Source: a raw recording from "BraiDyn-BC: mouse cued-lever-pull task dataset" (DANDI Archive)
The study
The collection pairs wide-field cortical calcium imaging with behaviour in 25 mice trained over 15 sessions to pull a lever for water, plus rest and sensory-stimulation recordings, to ask how cortex-wide activity relates to movement and learning.

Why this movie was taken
It is an awake resting recording made before the first training day; no tones or rewards, lever free to pull. Head-fixed male VG1-GC#63 (VGluT1-Cre::Ai162, 173 days old) expresses GCaMP6s in excitatory neurons, imaged through intact skull; signals are population activity, not single cells. Olfactory bulbs top, visual cortex bottom, left hemisphere left. Left panel: blue-excited fluorescence, fixed contrast. Right panel: blue minus violet dF/F against each pixel's 25th percentile in this clip, -4.8% (black) to +34.4% (white); brighter = more active, but some blood-flow signal remains on vessels. A 59.4 s excerpt, 199 frames, 9 raw frames averaged each (about 0.3 s), so faster changes are blurred. Spatial scale not recorded. Lever pulls: 0.1, 6.9-7.7, 18.6-19.3, 19.9, 21.1-22.0, 22.5-22.8, 24.7-25.6, 31.2-33.0 (brief, several), 36.7-37.2, 44.9-46.8 (two), 48.8-49.6, 51.1-51.6, 53.1-53.4 s; lick-sensor contacts at nearly the same times. Load-sensor movement is highest at 0-2 and 20-22 s, also raised at 8-10, 18-20, 32-34 and 56-58 s.

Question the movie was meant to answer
How does activity across dorsal cortex vary over time and place in an untrained resting mouse, and does it relate to spontaneous movement?

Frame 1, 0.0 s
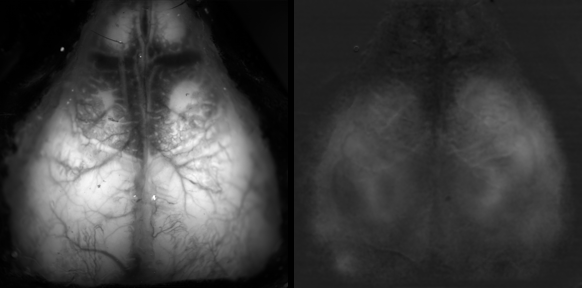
The dorsal cortex of an awake mouse is seen through intact skull, with frontal motor areas behind the olfactory bulbs, somatosensory cortex in the middle and to the sides, retrosplenial cortex along the midline, and visual cortex at the back. Excitatory neurons carry GCaMP6s. Spikes let calcium in through voltage-gated channels, calcium-bound GCaMP brightens, and the signal decays over roughly a second, so each point reports the recent summed activity of many cell bodies, dendrites and axons. Raw fluorescence also reflects expression, bone and absorbing blood in the branching vessels, so dF/F is the better guide to activity.

Callosal and thalamocortical connections usually tie the hemispheres together, and in other mice spontaneous movement and arousal drive broad cortical activation. With no cue or reward, this recording asks how much of that pattern exists before training.

Cortex starts moderately active: lateral frontal and somatosensory territory is above baseline on both sides, more strongly on the right, with paired arcs farther back, probably near the somatosensory-parietal border, and a small left posterolateral patch. Midline cortex is quieter. A pull begins at 0.1 s in a high-movement period, so this may be early or preparatory movement activity, but one frame cannot show that. Thin vessel-shaped streaks are probably residual blood-flow signal.

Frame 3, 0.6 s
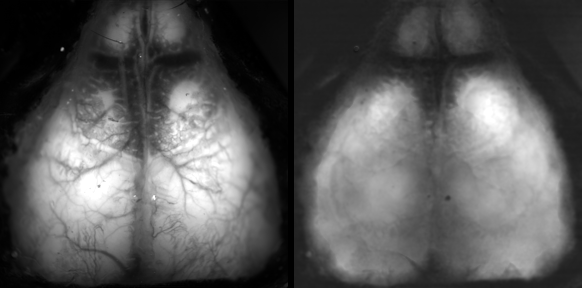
Excitatory neurons across nearly the whole dorsal cortex are recruited within about 0.6 s of the pull at 0.1 s, so movement in this untrained mouse comes with a cortex-wide calcium rise. At 0.3 s the right frontal motor area and right lateral somatosensory cortex lead. By 0.6 s both frontal areas are strongest, still right-biased, and lateral and posterior cortex have joined, absorbing the earlier paired arcs into a broad rise. Midline cortex brightens less.

The frontal peak probably combines forelimb and orofacial motor activity, since lick contacts accompany pulls. Sensory feedback and callosal spread could recruit other areas, while arousal-linked noradrenaline and acetylcholine, known to accompany movement in other mice, could raise excitability everywhere. The olfactory bulbs also rise, perhaps with sniffing.

Dilation of vessels usually lags by a second or more, so blood flow is an unlikely main cause. The right bias was already present at 0.0 s, but that average spans the brief pull, so it cannot separate preparation from the movement itself.

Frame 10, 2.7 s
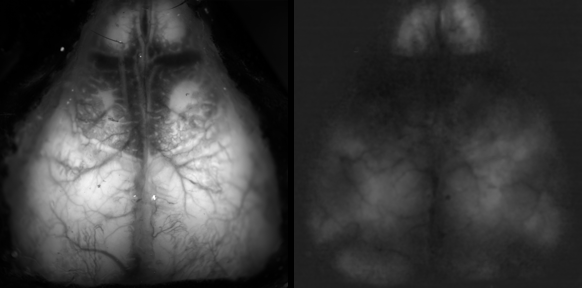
Excitatory activity peaks at about 0.9-1.2 s, then collapses across the cortex as the high-movement period (0-2 s) ends. The peak shifts backward: frontal motor areas lead to 0.9 s, lateral somatosensory cortex is strongest on both sides at 1.2 s, and by 1.8 s more medial somatosensory-parietal cortex stands out. Frontal cortex then falls to near-baseline by 2.7 s, while posterior patches remain faintly active. This order fits motor output followed by sensory feedback from limbs and body, but staggered inputs could produce it too.

Calcium is pumped out and GCaMP6s unbinds slowly, so a fall this fast implies that firing dropped sharply before 2 s. Darkening vessels suggest that incompletely corrected blood absorption steepens the decline.

The olfactory bulbs stay active as cortex quiets, probably because mitral and tufted cells follow sniffing rather than the pull. The brief midline streak at 0.9-1.2 s follows the venous sinus and is more likely blood flow or brain motion than neural activity.

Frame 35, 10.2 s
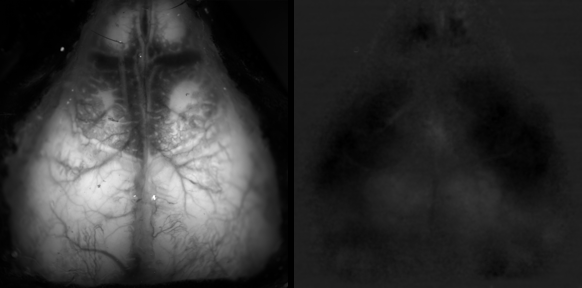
Excitatory neurons go through a second pull-linked cycle, repeating the first one's order. Cortex falls quiet by 3.9 s and is still near baseline at 6.6 s, just before the 6.9-7.7 s pull, so no strong preparatory build-up precedes it. By 7.8 s both hemispheres are active, most strongly right frontal and lateral somatosensory cortex. By 9.0 s frontal activity has weakened and paired medial somatosensory-parietal areas dominate, then nearly all of it is gone by 10.2 s.

The repeat strengthens the link to movement. Because movement stays raised at 8-10 s, the posterior phase may reflect continuing body movement and its sensory feedback rather than an echo of the pull. The right bias recurs, but in this study's later task the lever is pulled with the right forelimb, which the left hemisphere mainly controls. The pulling limb therefore doesn't readily explain it; face or other limb movements, or bone that dims left frontal cortex, might.

Lateral cortex dips below baseline after both episodes, through reduced firing or delayed, undercorrected blood absorption. The olfactory bulbs rise late and swing far below baseline at 5.1-6.6 s, so sniffing alone is less certain than I suggested; blood flow may contribute.

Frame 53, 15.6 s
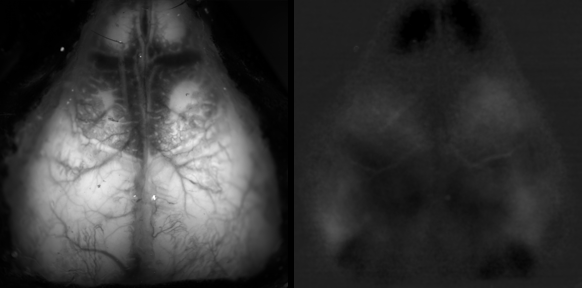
With no lever pull and no raised movement reading, excitatory neurons don't fall silent. They move into local activity that shifts every second or so, mostly weak but ending in a clear posterolateral activation. The lateral dip largely lifts by 11.1 s, leaving small low pockets in lateral somatosensory cortex. A right medial somatosensory patch stands out at 12.0 s, lateral cortex and a right posterior visual patch at 12.9 s, and a left posterolateral visual patch, with both frontal areas, at 13.8 s. By 14.7 s that left patch is below baseline. At 15.0-15.3 s posterolateral cortex rises on both sides, to about 16% on the left and 10% on the right, with both frontal areas. That approaches what this region reached after the first pull. By 15.6 s it has faded to weak frontal and lateral posterior activity, while medial somatosensory-parietal and parts of visual cortex are low.

Frontal and lateral areas largely rise as left-right pairs, consistent with callosal coupling or shared thalamic drive, while visual patches are less matched. Unseen whisking or licking could contribute, so this activity isn't necessarily internal. Frontal activation clearly doesn't require a pull.

The olfactory bulbs stay mostly well below baseline, moving separately from cortex; slower sniffing or blood absorption could explain this.

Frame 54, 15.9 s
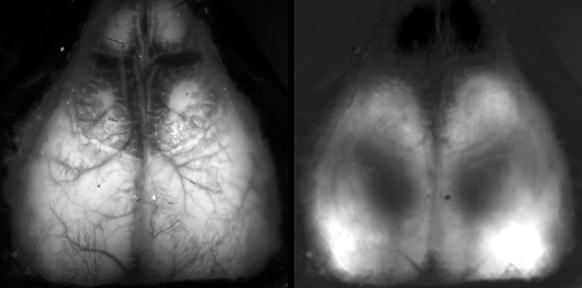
Excitatory neurons in visual cortex abruptly fire together on both sides, going from little net activity at 15.6 s to a peak that saturates the dF/F scale by 15.9 s, far more widely on the right. Frontal motor areas also rise strongly, and midline retrosplenial cortex moderately, while paired medial somatosensory-parietal areas barely join in. Those are the areas that dominated the late phase of the pull-linked episodes, so this is a different pattern, and no pull or raised movement reading accompanies it.

The fast rise argues against blood flow. In other mice, visual, retrosplenial and medial frontal areas are connected, so shared cortical or thalamic drive could recruit them together. Posterior visual patches dipped below baseline just beforehand, but posterolateral cortex had been active at 15.0-15.3 s and was still slightly raised. The event could therefore follow from that local activity as easily as from a rebound after silence, and an eye movement or unnoticed light could also contribute. Some GCaMP6 transgenic lines show abnormal, seizure-like synchrony [PMC5604087], which one frame cannot exclude.

The olfactory bulbs stay low, so this is not a brain-wide brightening.

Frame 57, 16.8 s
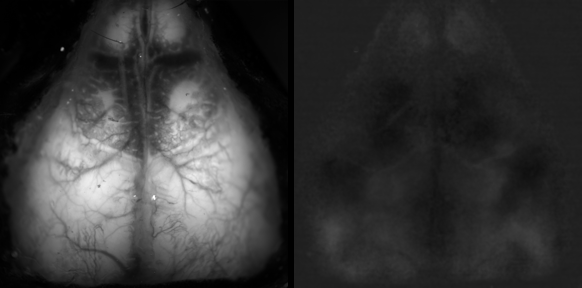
Excitatory neurons end this synchronous event as quickly as they began it: visual cortex is still strongly active at 16.2 s, fades steeply by 16.5 s and leaves only weak posterolateral remnants at 16.8 s. Frontal and retrosplenial activity falls over the same interval, so the pattern decays in place rather than travelling. The medial somatosensory-parietal areas never take over as they did after pulls, supporting a separate kind of event, perhaps without the body feedback I proposed there.

Such a rapid fall implies that firing stopped almost together, probably through inhibition or loss of shared drive. Undercorrected blood absorption may steepen it and add to the dips in frontal and lateral somatosensory cortex. No sustained or repeating discharge follows, which argues against a prolonged seizure but not a brief abnormal burst.

The olfactory bulbs recover abruptly between 16.2 and 16.5 s as cortex quiets. That speed is hard to explain by vessel dilation alone, making a sniff-related neural contribution more plausible, though breathing isn't measured.

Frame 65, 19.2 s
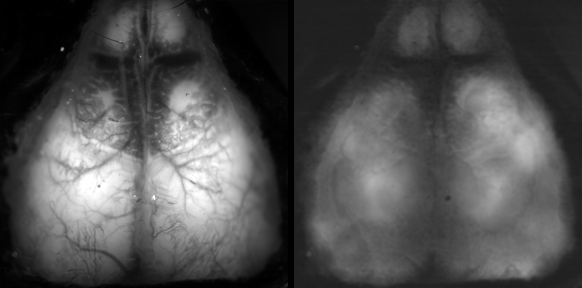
Excitatory neurons go from a post-event trough to another cortex-wide surge with the 18.6-19.3 s pull. The trough is deepest at 17.1-17.7 s in frontal, lateral somatosensory and visual cortex, while the medial somatosensory-parietal areas, which barely joined the synchronous event, dip less and recover sooner. Reduced firing after the burst probably explains most of this. Blood inflow commonly peaks 1-2 s after strong activity and could add to it, but the surface vessels have darkened only slightly.

Cortex partly recovers but is still low at 18.3 s, again showing no strong build-up before the pull. By 18.9 s nearly all of it is active, and by 19.2 s right frontal and lateral somatosensory cortex lead, with a bright left medial patch. The right bias recurs, but medial areas now rise alongside frontal cortex, so the front-to-back sequence I described is not fixed. Body movement, raised at 18-20 s, may be driving sensory feedback from the outset.

The olfactory bulbs dip sharply at 18.3 s, then rise with cortex, possibly through altered sniffing or brain motion.

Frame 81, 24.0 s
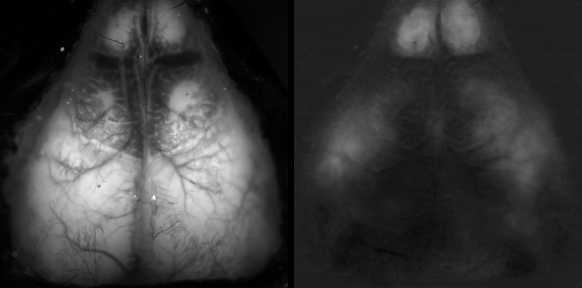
Repeated pulling and the strongest body movement (20-22 s) hold excitatory neurons in a longer surge than after the earlier pulls. Nearly all cortex is strongly active by 20.1 s, and lateral somatosensory cortex peaks on both sides at 20.7 s, saturating the scale most widely on the right, as expected if ongoing limb, face and whisker feedback adds to motor output. Visual and medial areas then fade while frontal and lateral cortex stay active through the pulls to 22.5 s, so the initial global drive, perhaps arousal, wanes before the sensorimotor drive. Darkening vessels suggest that blood absorption deepens the fade.

Visual cortex then rebounds on both sides, starting at 22.8 s while the last pull is still under way and peaking at 23.1 s, right-biased. Medial parietal cortex stays low, and visual cortex is back near or below baseline by 24.0 s. This resembles the 15.9 s event but with little retrosplenial involvement. Such bursts can therefore accompany movement, which weakens my contrast between resting and pull-linked patterns. Eye movement remains possible. The olfactory bulbs stay high as posterior cortex falls quiet, while frontal and lateral somatosensory cortex remain active at roughly 5-8%.

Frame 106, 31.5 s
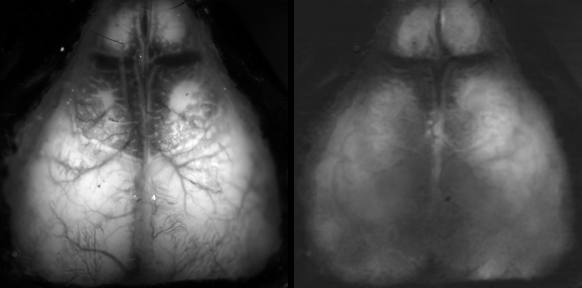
Excitatory neurons pass from a pull-linked sensorimotor surge through quiet into another visual-retrosplenial event, then into the next pull. With the 24.7-25.6 s pull, frontal and lateral somatosensory areas surge on both sides, right-biased, and fade in place to near baseline by 27.6 s, without the medial parietal phase of the first pulls.

After weak left posterolateral activity at 29.1 s, visual cortex jumps within 0.3 s to about 15% on both sides at 30.0 s, roughly half the strength of the 15.9 s event, with paired retrosplenial and weaker medial frontal activity, while lateral frontal and somatosensory cortex stay at baseline. It declines through 30.6 s but hasn't ended when the pull begins. That selectivity suggests a shared visual-midline network, driven internally or by eye movement, rather than general arousal. It starts 1.2 s before the 31.2 s pull, but earlier pulls lacked such a precursor, so preparation is uncertain. Frontal and lateral cortex begin to rise at 30.9 s, just before the pull.

By 31.5 s nearly all cortex is active, right frontal-somatosensory most strongly. The narrow midline streak returns with both pulls, favouring brain motion or sinus blood; the paired retrosplenial signal is more probably neural.

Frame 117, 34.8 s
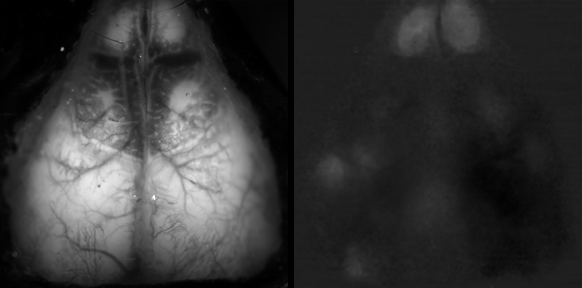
Repeated brief pulls (31.2-33.0 s) and raised body movement (32-34 s) hold excitatory neurons in frontal and lateral somatosensory cortex active for about 3 s, while the rest of the cortex drops out earlier. The right frontal motor area peaks at 32.1 s. Activity then evens out between the hemispheres, with a left lateral somatosensory focus standing out by 33.0 s, perhaps face or whisker feedback. Posterior cortex dims by 33.6 s, but the sensorimotor areas last to 34.2 s and then fade within 0.6 s, soon after the movement ends. As at 20-22 s, a brief global drive seems to wane before a sustained sensorimotor one, with no medial parietal phase.

At 34.8 s weak left lateral and posterolateral patches remain, while right somatosensory-parietal cortex is well below baseline. Delayed blood absorption or suppressed firing could cause that one-sided dip. The olfactory bulbs stay active.

The midline streak vanishes at 32.7 s and returns with the 33.0 s pull, fast for a blood-volume change. Yet the cortex doesn't shift sideways as this happens, so brain motion would have to be in depth, and a brief change in sinus filling remains possible.

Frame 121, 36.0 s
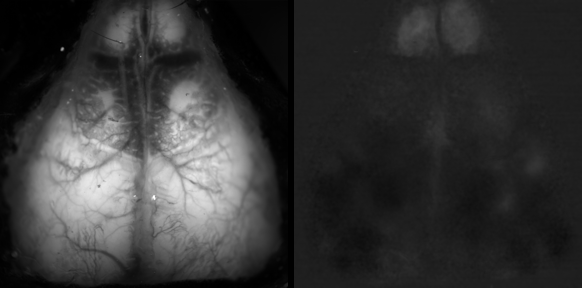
Between pulls, excitatory neurons produce a weak, brief frontal-somatosensory activation, then quieten again. Frontal motor and lateral somatosensory areas rise on both sides by 35.1 s, right frontal most strongly, and fade from 35.7 s. The left lateral somatosensory focus seen at 34.8 s is joined by a similarly placed right focus, which outlasts it. Such paired recruitment fits callosal or shared thalamic drive, though small unmeasured whisker or face movements could engage the two sides unequally. A smaller patch behind the right focus has no clear left partner, so local activity probably contributes too.

The one-sided right dip partly lifts within 0.3 s, too fast for blood absorption alone, which makes suppressed firing a more likely contributor. By 36.0 s frontal cortex is near baseline and posterior pockets are low on both sides, so no build-up is evident 0.7 s before the next pull. The olfactory bulbs remain active, slightly weaker.

A faint midline streak reappears without a pull, so pull-related brain motion cannot be its only source.

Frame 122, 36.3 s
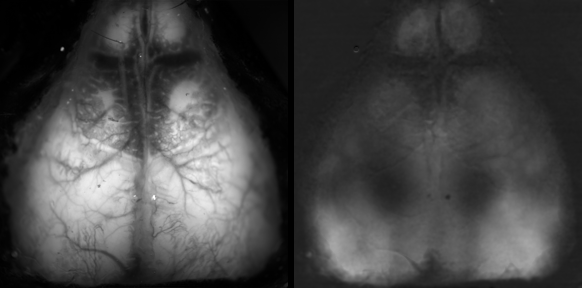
Excitatory neurons in visual cortex fire together on both sides within about 0.3 s, taking posterior and posterolateral cortex from below baseline to strongly active, though weaker than at 15.9 s. Frontal, lateral somatosensory and midline retrosplenial areas rise more modestly, while paired medial somatosensory-parietal areas stay near baseline as islands beside the active visual cortex. This is closest to the 15.9 s event, including a dip in posterior visual cortex just beforehand, so the pattern recurs and probably reflects a shared cortical or thalamic drive that largely bypasses the medial parietal areas. Eye movement remains possible.

The olfactory bulbs don't brighten with visual cortex, which argues against a general illumination or blood-flow change.

The event comes about 0.4 s before the 36.7 s pull, the second to precede one, after the 1.2 s lead at 30.0 s. My earlier statement that no build-up was evident at 36.0 s holds only for that moment. A link to movement initiation or arousal is possible, but two cases could be coincidence, and the 15.9 s event had no pull close behind it, so a pull isn't an obligatory consequence.

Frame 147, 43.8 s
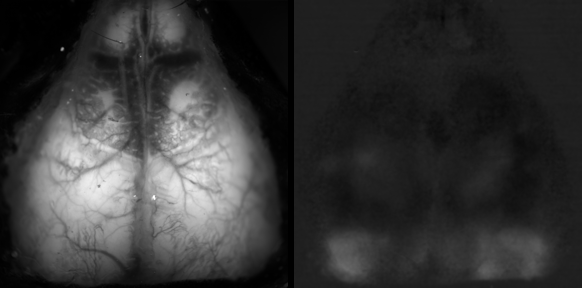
Excitatory neurons carry the visual event to its peak, switch to the pull-linked sensorimotor pattern, then settle into several seconds of weak activity, mostly in visual cortex. Visual cortex climbs further to 21-29% at 36.6 s, nearly as strong as at 15.9 s, as frontal and lateral areas start rising with the pull. At 37.5 s, just after the 36.7-37.2 s pull, those areas are strongly active on both sides while visual cortex has faded, consistent with motor output plus limb and face feedback. By 38.7 s most cortex is at or below baseline, with a small left lateral somatosensory focus surviving. Undercorrected blood absorption could add at first, but vessels regain their resting contrast by about 39.3 s, so the dip persisting in right frontal-lateral cortex at 40.2 s more probably reflects low firing.

A mostly left visual patch at 39.9 s becomes a pair by 40.2 s, nearly gone at 41.4 s, and paired patches return from 42.6 to 43.8 s, without frontal or clear retrosplenial recruitment. Visual cortex can therefore activate bilaterally without the wider network, probably through shared thalamic or callosal drive, or eye movements. Faint paired medial somatosensory-parietal spots accompany it at 42.6 s, so those areas are not always bypassed.

The olfactory bulbs outlast the sensorimotor surge, then fall below baseline by 42.6 s.

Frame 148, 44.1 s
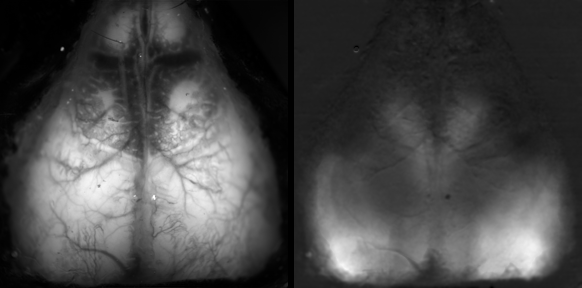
Excitatory neurons in visual cortex step from weak paired activity to a strong bilateral burst within about 0.3 s, brightest in the posterolateral foci already active at 43.8 s and nearly saturating on the right. The activity extends forward along both lateral edges, probably into auditory or temporal association cortex. Paired medial frontal areas and midline retrosplenial cortex join more moderately, while medial somatosensory-parietal cortex rises weakly and anterolateral frontal-somatosensory cortex stays near baseline. This selective pattern most resembles the 30.0 s event, supporting a recurring visual-midline network rather than uniform arousal.

Here the burst grows from existing visual activity, so a preceding dip in visual cortex is not required. Local visual activity may instead recruit the wider network, or both may follow a strengthening shared thalamic drive or eye movement. The olfactory bulbs remain low.

The burst comes 0.8 s before the 44.9 s pull, after leads of 1.2 s at 30.0 s and 0.4 s at 36.3 s. That fits a link to movement initiation or arousal, but pulls are frequent enough that coincidence remains a real alternative.

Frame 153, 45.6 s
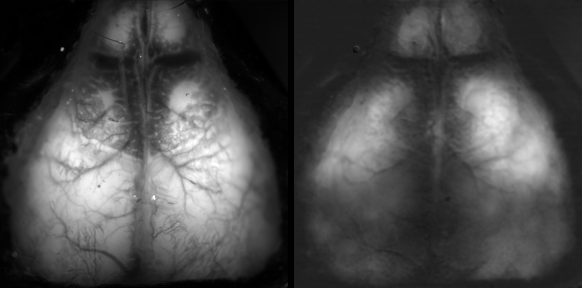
Excitatory neurons hand over from the visual-midline burst to the sensorimotor pattern as the mouse begins to pull. Visual cortex reaches its peak at 44.4 s, about 30% on the right, while anterolateral frontal and lateral somatosensory areas start to rise. By 44.7 s visual cortex has dropped by about a third and those areas are clearly active on both sides, and they strengthen to 45.6 s, most on the right, as visual cortex fades further. The 44.4 s rise slightly precedes the 44.9 s pull, so it may be motor preparation or movement the lever didn't register, refining my earlier view that pulls lack build-up.

Medial parietal cortex stays low throughout, with only a faint right patch at 45.3 s, so activity is replaced rather than swept forward as a wave. Arousal or movement onset may suppress the visual-midline state while recruiting motor circuits; continued pulling and limb and face feedback probably sustain the rise.

The olfactory bulbs jump at 44.7 s, consistent with sniffing. The broad retrosplenial signal gives way to the narrow midline streak, so brain motion may also contribute to the midline change.

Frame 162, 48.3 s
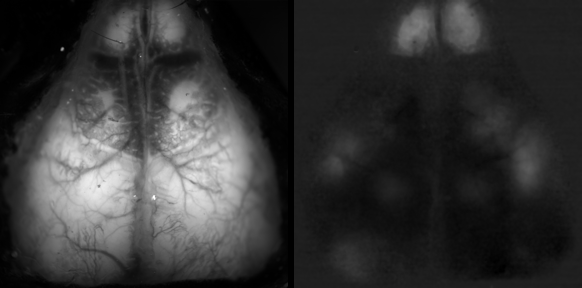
Excitatory neurons in frontal motor and lateral somatosensory cortex stay strongly active on both sides, right-biased, until pulling ends at 46.8 s, then wind down in place over about 1.5 s. Ongoing motor output and limb or face feedback probably sustain the plateau, as at 20-22 and 31-34 s. Frontal activity fades first, while lateral somatosensory foci survive to 48.3 s, strongest on the right, perhaps with residual whisker or face input.

During the wind-down, a left posterolateral visual patch activates by 47.4 s with only a faint right counterpart, then fades. Visual cortex can therefore activate largely on one side, favouring local or lateralised input over purely shared drive.

By 48.3 s most cortex is below baseline, probably from reduced firing plus undercorrected blood absorption. Paired medial parietal spots stand out only against that dip, a weak echo at most of the first pulls' late phase. The olfactory bulbs stay active. With the next pull 0.5 s away, no visual-midline burst is visible, so such a precursor is not consistent.

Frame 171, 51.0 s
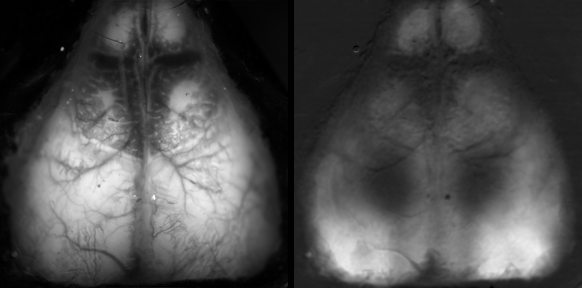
Excitatory neurons complete another sensorimotor episode, then enter a strong visual-midline burst. At 48.6 s, just before the 48.8 s pull, only the left posterolateral visual patch clearly strengthens. By 49.2 s frontal motor and lateral somatosensory cortex are active on both sides. They remain strong and right-biased at 49.8 s, then fade in place by 50.4 s, soon after the pull ends, as expected when motor output and limb or face feedback stop.

The left visual patch reappears at 50.4 s, visual cortex rises weakly on both sides at 50.7 s, and it then jumps to about 22-28% on both sides at 51.0 s. Retrosplenial and frontal areas join moderately, while medial parietal areas stay near baseline. Local left activity may help recruit the wider network, but it also occurred at 48.6 s without a burst, so a stronger shared thalamic or arousal drive is probably needed.

The main jump coincides with the onset of the 51.1 s pull, and vessel edges suggest slight brain motion, so movement may already be under way. Three of the six bursts so far begin within a second before a pull, which such frequent pulling could produce by chance.

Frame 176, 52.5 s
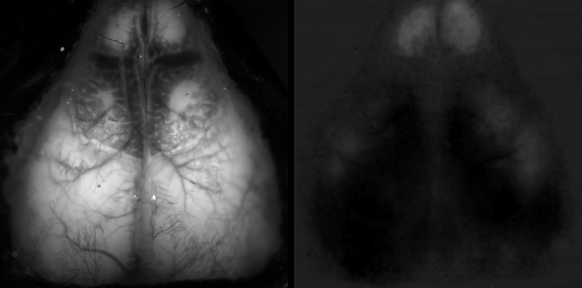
Excitatory neurons hand over abruptly from the visual-midline burst to the sensorimotor pattern as the 51.1-51.6 s pull begins. Within 0.3 s, visual cortex falls by about half while frontal motor and lateral somatosensory cortex rise on both sides, right-biased. Medial parietal cortex stays low, so, as at 44.7 s, one network replaces another without a wave crossing between them. Movement onset may suppress the visual state. GCaMP6s usually loses calcium more slowly than this, so imperfect blood correction could exaggerate the drop, though the 15.9 s burst also halved within 0.3 s; the accompanying brain motion is too slight to explain so broad a change.

Right visual cortex stays active at about 10% until 51.9 s, when the left is already near baseline, and fades by 52.2 s. One-sided visual activity is therefore not confined to the left, favouring local input or an eye movement.

Sensorimotor activity outlasts the pull, then collapses by 52.5 s to weak lateral foci, with most cortex below baseline. Reduced firing plus delayed blood absorption fits this trough. The olfactory bulbs stay active. No burst is visible 0.6 s before the next pull.

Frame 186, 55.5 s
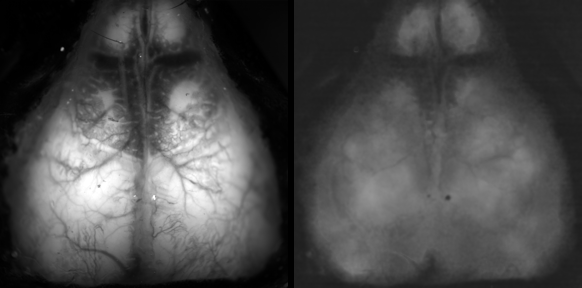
Excitatory neurons complete another brief pull-linked episode, then almost the whole dorsal cortex activates without a recorded pull. With the 53.1-53.4 s pull, frontal motor and lateral somatosensory cortex rise on both sides, right-biased, while paired posterior visual patches brighten alongside them. The sensorimotor and visual patterns can therefore overlap, so the replacement I described at 44.7 and 51.3 s is not obligatory. Both fade by 54.0 s, soon after the pull ends.

After weak frontal and lateral activity at 54.9 s, a broad rise by 55.5 s includes the medial somatosensory-parietal areas that most recent episodes spared, slightly stronger on the left. Body movement, raised at 56-58 s, may already be starting, with arousal exciting cortex broadly and trunk or limb feedback recruiting medial areas; preparation is also possible. This supports a link between medial activation and body movement rather than lever pulling itself. The medial rise of about 13% within 0.3 s argues against blood flow as the main cause. The olfactory bulbs climb more gradually, from about 5% at 54.6 s to 11% at 55.5 s.

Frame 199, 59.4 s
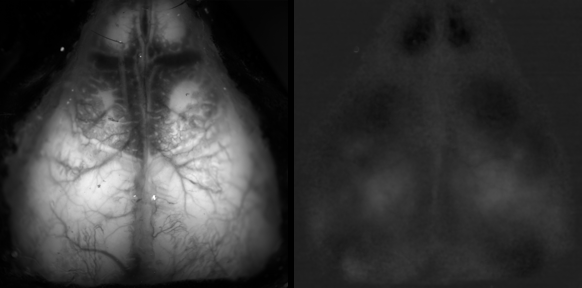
Excitatory neurons carry the broad rise into a large surge with no recorded pull, during raised body movement (56-58 s). At 56.1-56.4 s the paired medial somatosensory-parietal areas are strongest, near saturation on the left, with visual and posterolateral cortex also high. Frontal cortex joins more weakly and is near baseline by 56.7 s. By 57.6 s frontal and anterolateral cortex lie far below baseline while the medial areas persist, then fade to weak patches by 59.4 s.

This repeats the late phase of the first two episodes without a lever pull, supporting trunk or hindlimb feedback as the drive. During the strongest movement (20-22 s) the medial areas also rose, to about 22%, but lateral cortex exceeded them and no medial-dominated phase followed, so the type of movement, such as a posture shift, probably matters more than its amount. Darkened vessels suggest blood absorption deepens the frontal trough.

The olfactory bulbs surge to a peak at 56.7 s, then drop below baseline by 58.2 s; sniffing, arousal or blood flow could contribute. Movement-related activity thus exists before training, but follows several regional patterns.

